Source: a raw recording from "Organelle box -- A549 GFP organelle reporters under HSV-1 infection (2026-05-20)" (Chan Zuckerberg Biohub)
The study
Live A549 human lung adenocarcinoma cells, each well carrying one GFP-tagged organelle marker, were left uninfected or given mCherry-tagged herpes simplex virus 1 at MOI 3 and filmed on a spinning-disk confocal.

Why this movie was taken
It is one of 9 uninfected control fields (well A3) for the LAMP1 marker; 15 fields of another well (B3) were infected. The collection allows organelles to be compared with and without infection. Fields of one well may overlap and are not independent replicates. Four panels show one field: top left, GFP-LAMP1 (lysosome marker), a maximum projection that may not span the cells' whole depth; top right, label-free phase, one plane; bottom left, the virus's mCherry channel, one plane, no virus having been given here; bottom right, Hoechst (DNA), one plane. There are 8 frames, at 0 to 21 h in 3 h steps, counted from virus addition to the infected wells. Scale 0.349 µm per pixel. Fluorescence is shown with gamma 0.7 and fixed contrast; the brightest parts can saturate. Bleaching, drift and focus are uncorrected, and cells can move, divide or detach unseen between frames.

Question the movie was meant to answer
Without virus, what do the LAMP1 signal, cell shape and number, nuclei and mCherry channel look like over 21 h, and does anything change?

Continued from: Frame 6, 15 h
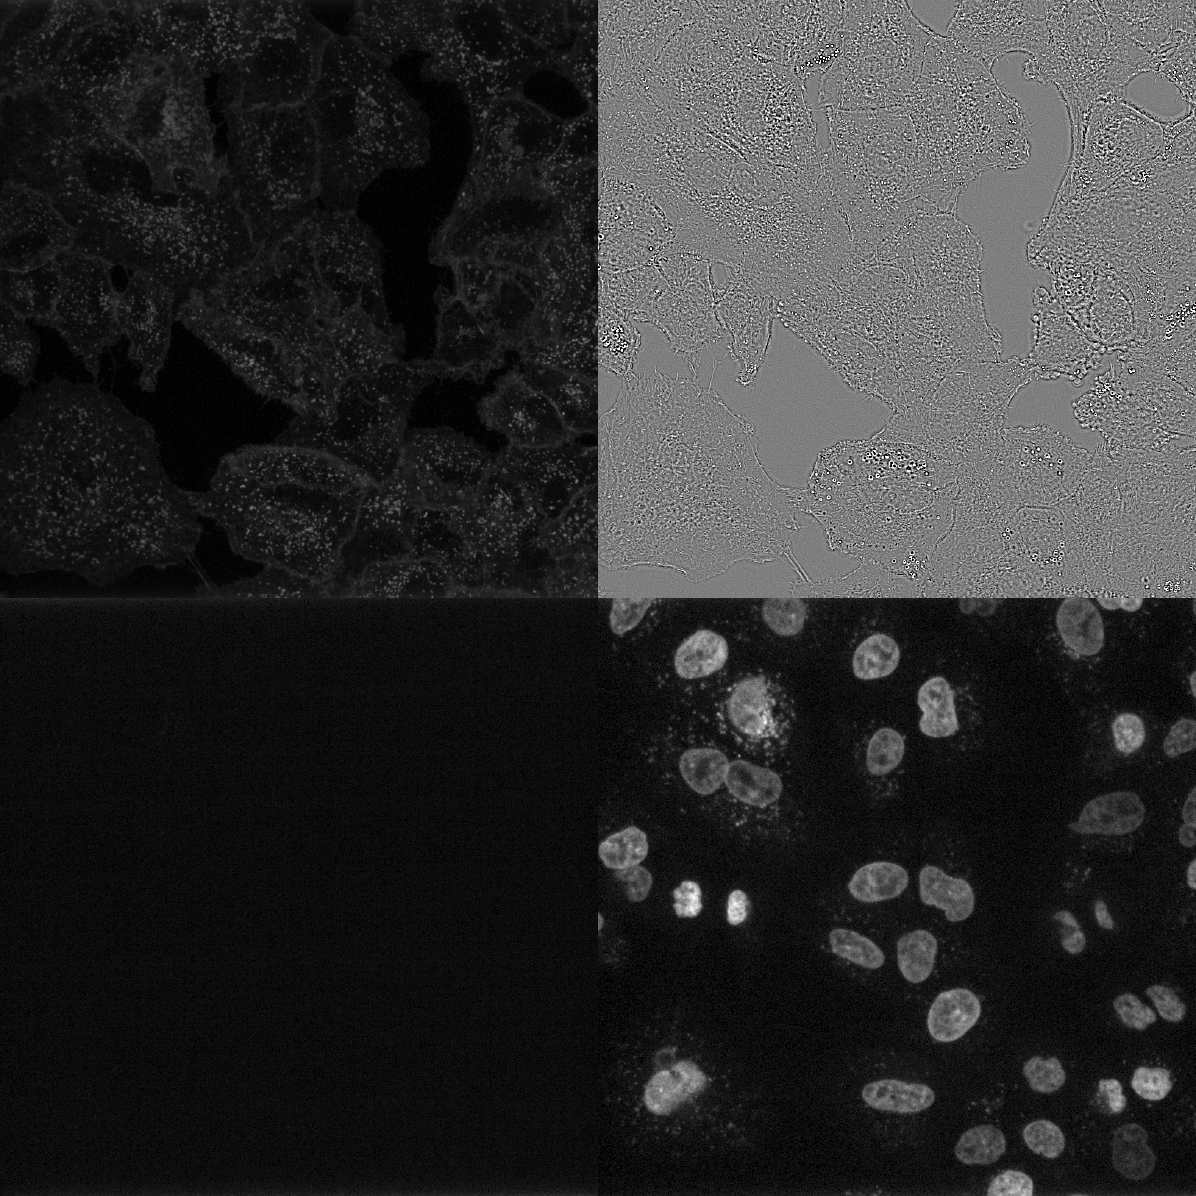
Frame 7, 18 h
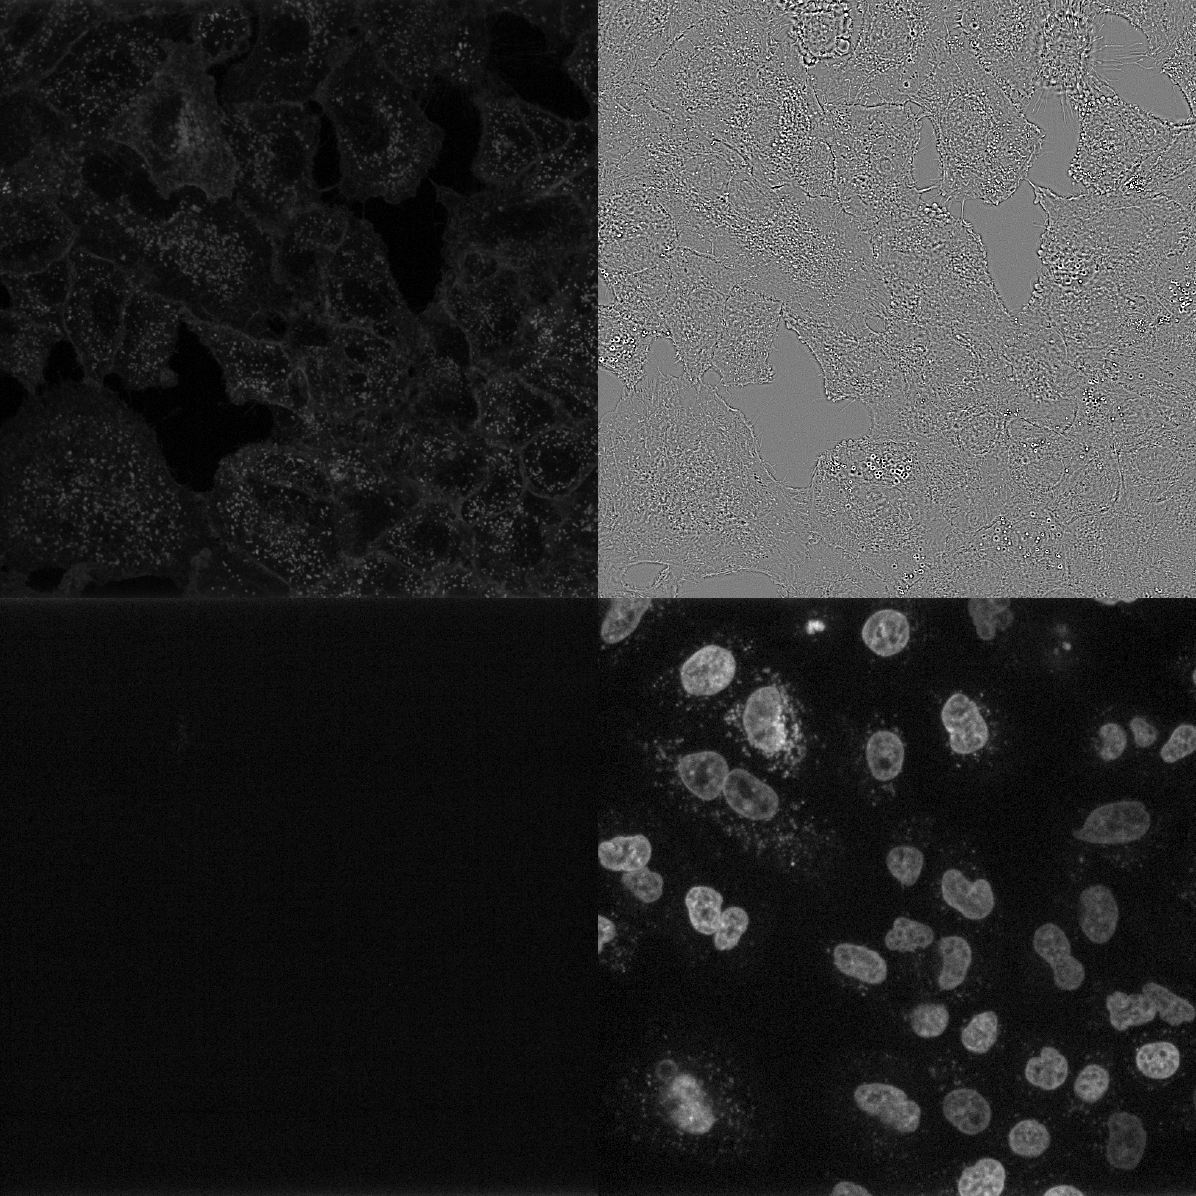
Division is now the main process adding cells to this uninfected sheet. The daughters left of the central island have entered interphase: their compact chromatin has expanded into larger, textured nuclei that now touch, and the cells have respread. In the central island, two large nuclei of about 250-290 µm² appear to have been replaced by pairs of about 150 µm², as does one smaller nucleus at the upper right, so three more divisions are likely. The two compact nuclei to the right of the island have also expanded, into an oval and a dumbbell-shaped nucleus with normal texture, as expected of daughters re-entering interphase.

At the upper edge, two cells have rounded up, one beside retraction fibres and a widened gap. Their large nuclei have given way to a small bright mass in one and faint specks in the other. Mitosis, with most chromatin outside the plane, is likely, but early death is not excluded.

Respreading and migrating cells have closed the lower-right hole and narrowed other gaps. At the left edge a few unusually bright LAMP1 puncta have appeared, probably in a cell entering the field. LAMP1 is otherwise punctate, except for the hazy clump beside the folded nucleus. mCherry stays near background, with a barely visible trace at that clump, possibly lysosomal autofluorescence.

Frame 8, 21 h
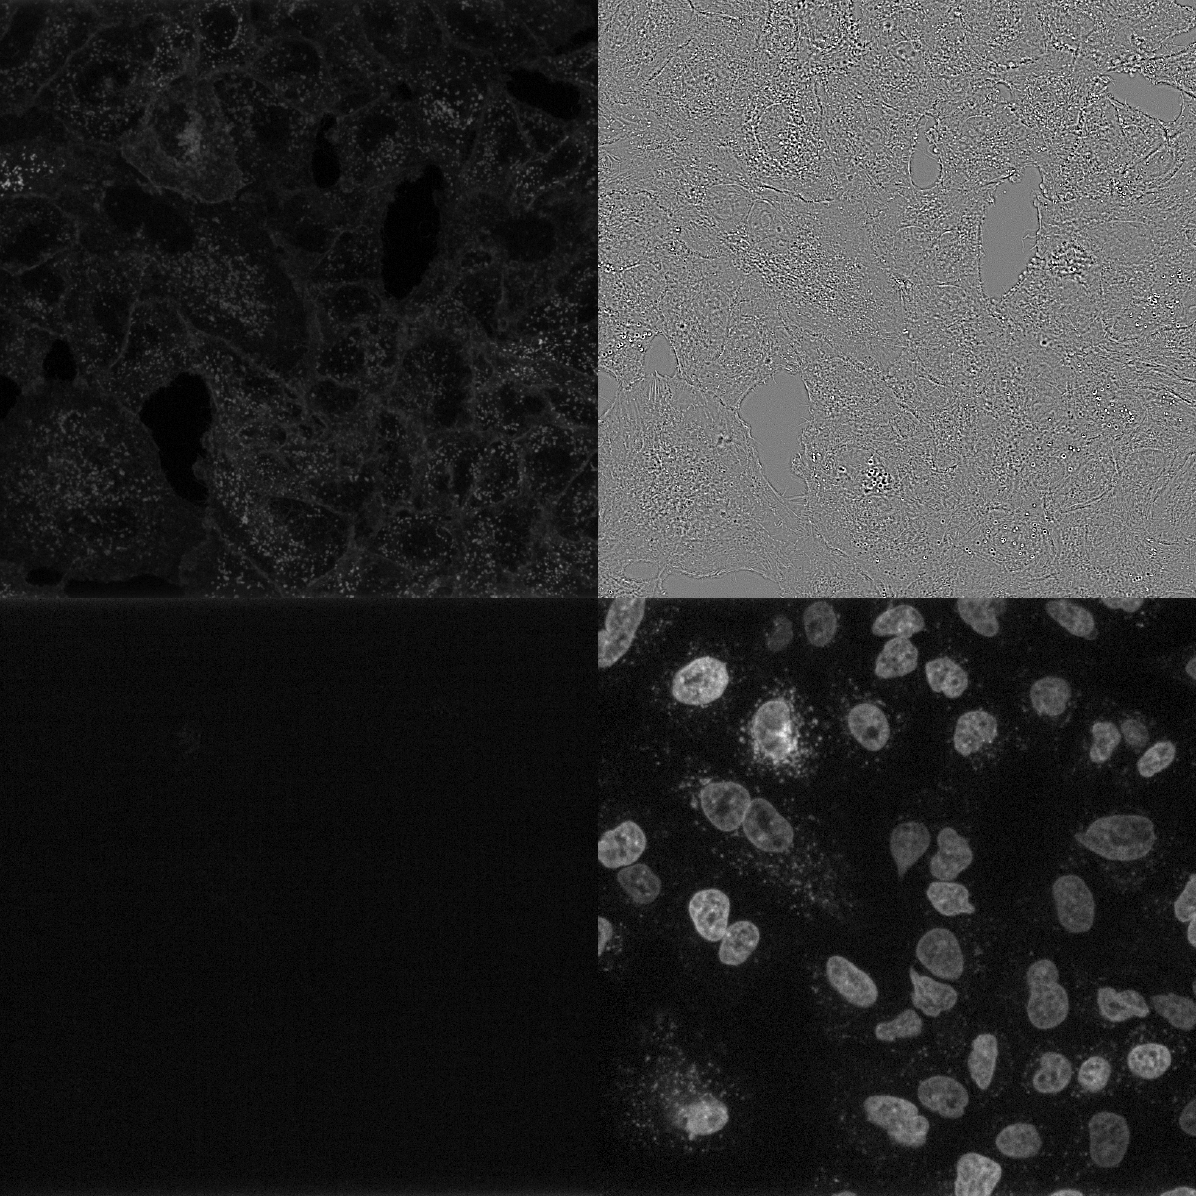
The uninfected cells have nearly completed their sheet, through further division and continued spreading, and now cover about 90% of the field. Where two cells had rounded at the upper edge, respread cells now hold textured interphase nuclei. There are more nuclei there than before and no blebs or debris, so mitosis now looks far likelier than early death. Just below and between them, two other large nuclei appear to have been replaced by pairs of smaller ones, so two more divisions probably account for much of the rest of the increase.

Surrounding cells have drawn the gaps into small, smooth-edged holes. In the crowded central island, several nuclei have become teardrop-shaped or pointed, probably because neighbours and cytoskeleton squeeze them.

Most cells keep punctate LAMP1 and border signal, though puncta contrast has fallen by about 40% since 0 h. At the left edge, large bright puncta first glimpsed at 18 h now extend farther in, so a different cell is probably moving into view. Beside the folded nucleus, the faint mCherry trace persists where LAMP1 and Hoechst specks cluster. Equally bright nuclei and LAMP1 puncta elsewhere give no comparable trace, which favours lysosomal autofluorescence over bleed-through.

Over 21 h, then, virus-free cells changed shape, nuclear outline and lysosome position while multiplying, without widespread rounding, loss or LAMP1 collapse.

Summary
A549 cells crawl, join neighbours and divide. LAMP1 sits in late endosome and lysosome membranes, with a smaller pool at the cell surface. At 0 h, small islands covered about half the substrate. Through 9 h cells mainly migrated and changed polarity; a binucleate cell advanced as a sheet, with LAMP1 puncta massed between its nuclei and front. The lower-left cell's forward puncta at 6 h were mostly perinuclear again by 9 h, so lysosome position there changed with cell shape, probably through microtubule transport. By 12 h islands were merging, some nuclei had enlarged, and the binucleate cell had nearly stopped, probably on neighbour contact. The clearest division appeared at 15 h, as one cell became two with compact chromatin that later re-expanded; at least four others are likely by 15 h and more by 18 and 21 h. By 21 h a nearly continuous sheet covered about 90% of the field. Visible nuclei had roughly doubled, from 24 to about 50, through division plus some arrivals.

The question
Yes, uninfected cells change considerably. They spread, lose isolated shapes, multiply and close gaps (0, 12, 21 h). Nuclei move, fold, grow and divide but mostly keep interphase texture; compact mitotic or early post-mitotic chromatin appears at 15 and 18 h. LAMP1 stays punctate with border signal in most cells but dims steadily: mean signal over cells falls by about a third and puncta contrast by about 40%. Two other uninfected fields lose about 20% and 30%, so bleaching, dilution by growth and division, or flattening could explain it. In one cell, with a folded nucleus, LAMP1 changes from coarse puncta to haze plus a clump from 6 h. mCherry stays near background except for faint specks, most clearly in that cell at 0, 18 and 21 h; other uninfected fields have similar ones. No widespread rounding or loss appears.

The movie answers clearly for shape, number and gross nuclear state, but partly for LAMP1 amount and division counts. One field cannot establish well-wide variability or virus effects. In one infected field examined for contrast, mCherry rose strongly and cell cover fell from nearly complete to about 60%.

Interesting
1. Hoechst specks coincide with LAMP1 puncta at every time, so dye or degraded DNA in endolysosomes is likely (high confidence for location). In the cell with the folded nucleus, LAMP1 puncta lose contrast between 3 and 6 h, and the later mCherry trace sits in the same clump. Lysosomal stress with autofluorescent residue would fit (low to moderate confidence). Bright nuclei and puncta elsewhere give no such trace, which argues against simple bleed-through. Test with unstained cells, single-dye controls, a pH probe and bafilomycin.

2. The binucleate cell and the large lower-left cell showed no division while neighbours divided. The latter's satellite body did not turn with its nucleus, suggesting a micronucleus rather than a bleb. Abnormal ploidy or DNA damage may have stalled them, since A549 has wild-type p53 [PMC6835885]; confidence is low because 21 h is roughly one cycle. Test with longer imaging, FUCCI and p21 or γH2AX staining.

3. Beaded margins in phase on many isolated cells (0 to 6 h) largely disappeared as the sheet closed. LAMP1-containing surface membrane outlines the same scallops, favouring blebs or ruffles that subside on contact; refractile granules inside some cells persist and are probably something else, such as lipid droplets. The change is fairly clear, its cause uncertain. Test with membrane, actin and droplet dyes at matched densities, and by reopening gaps.

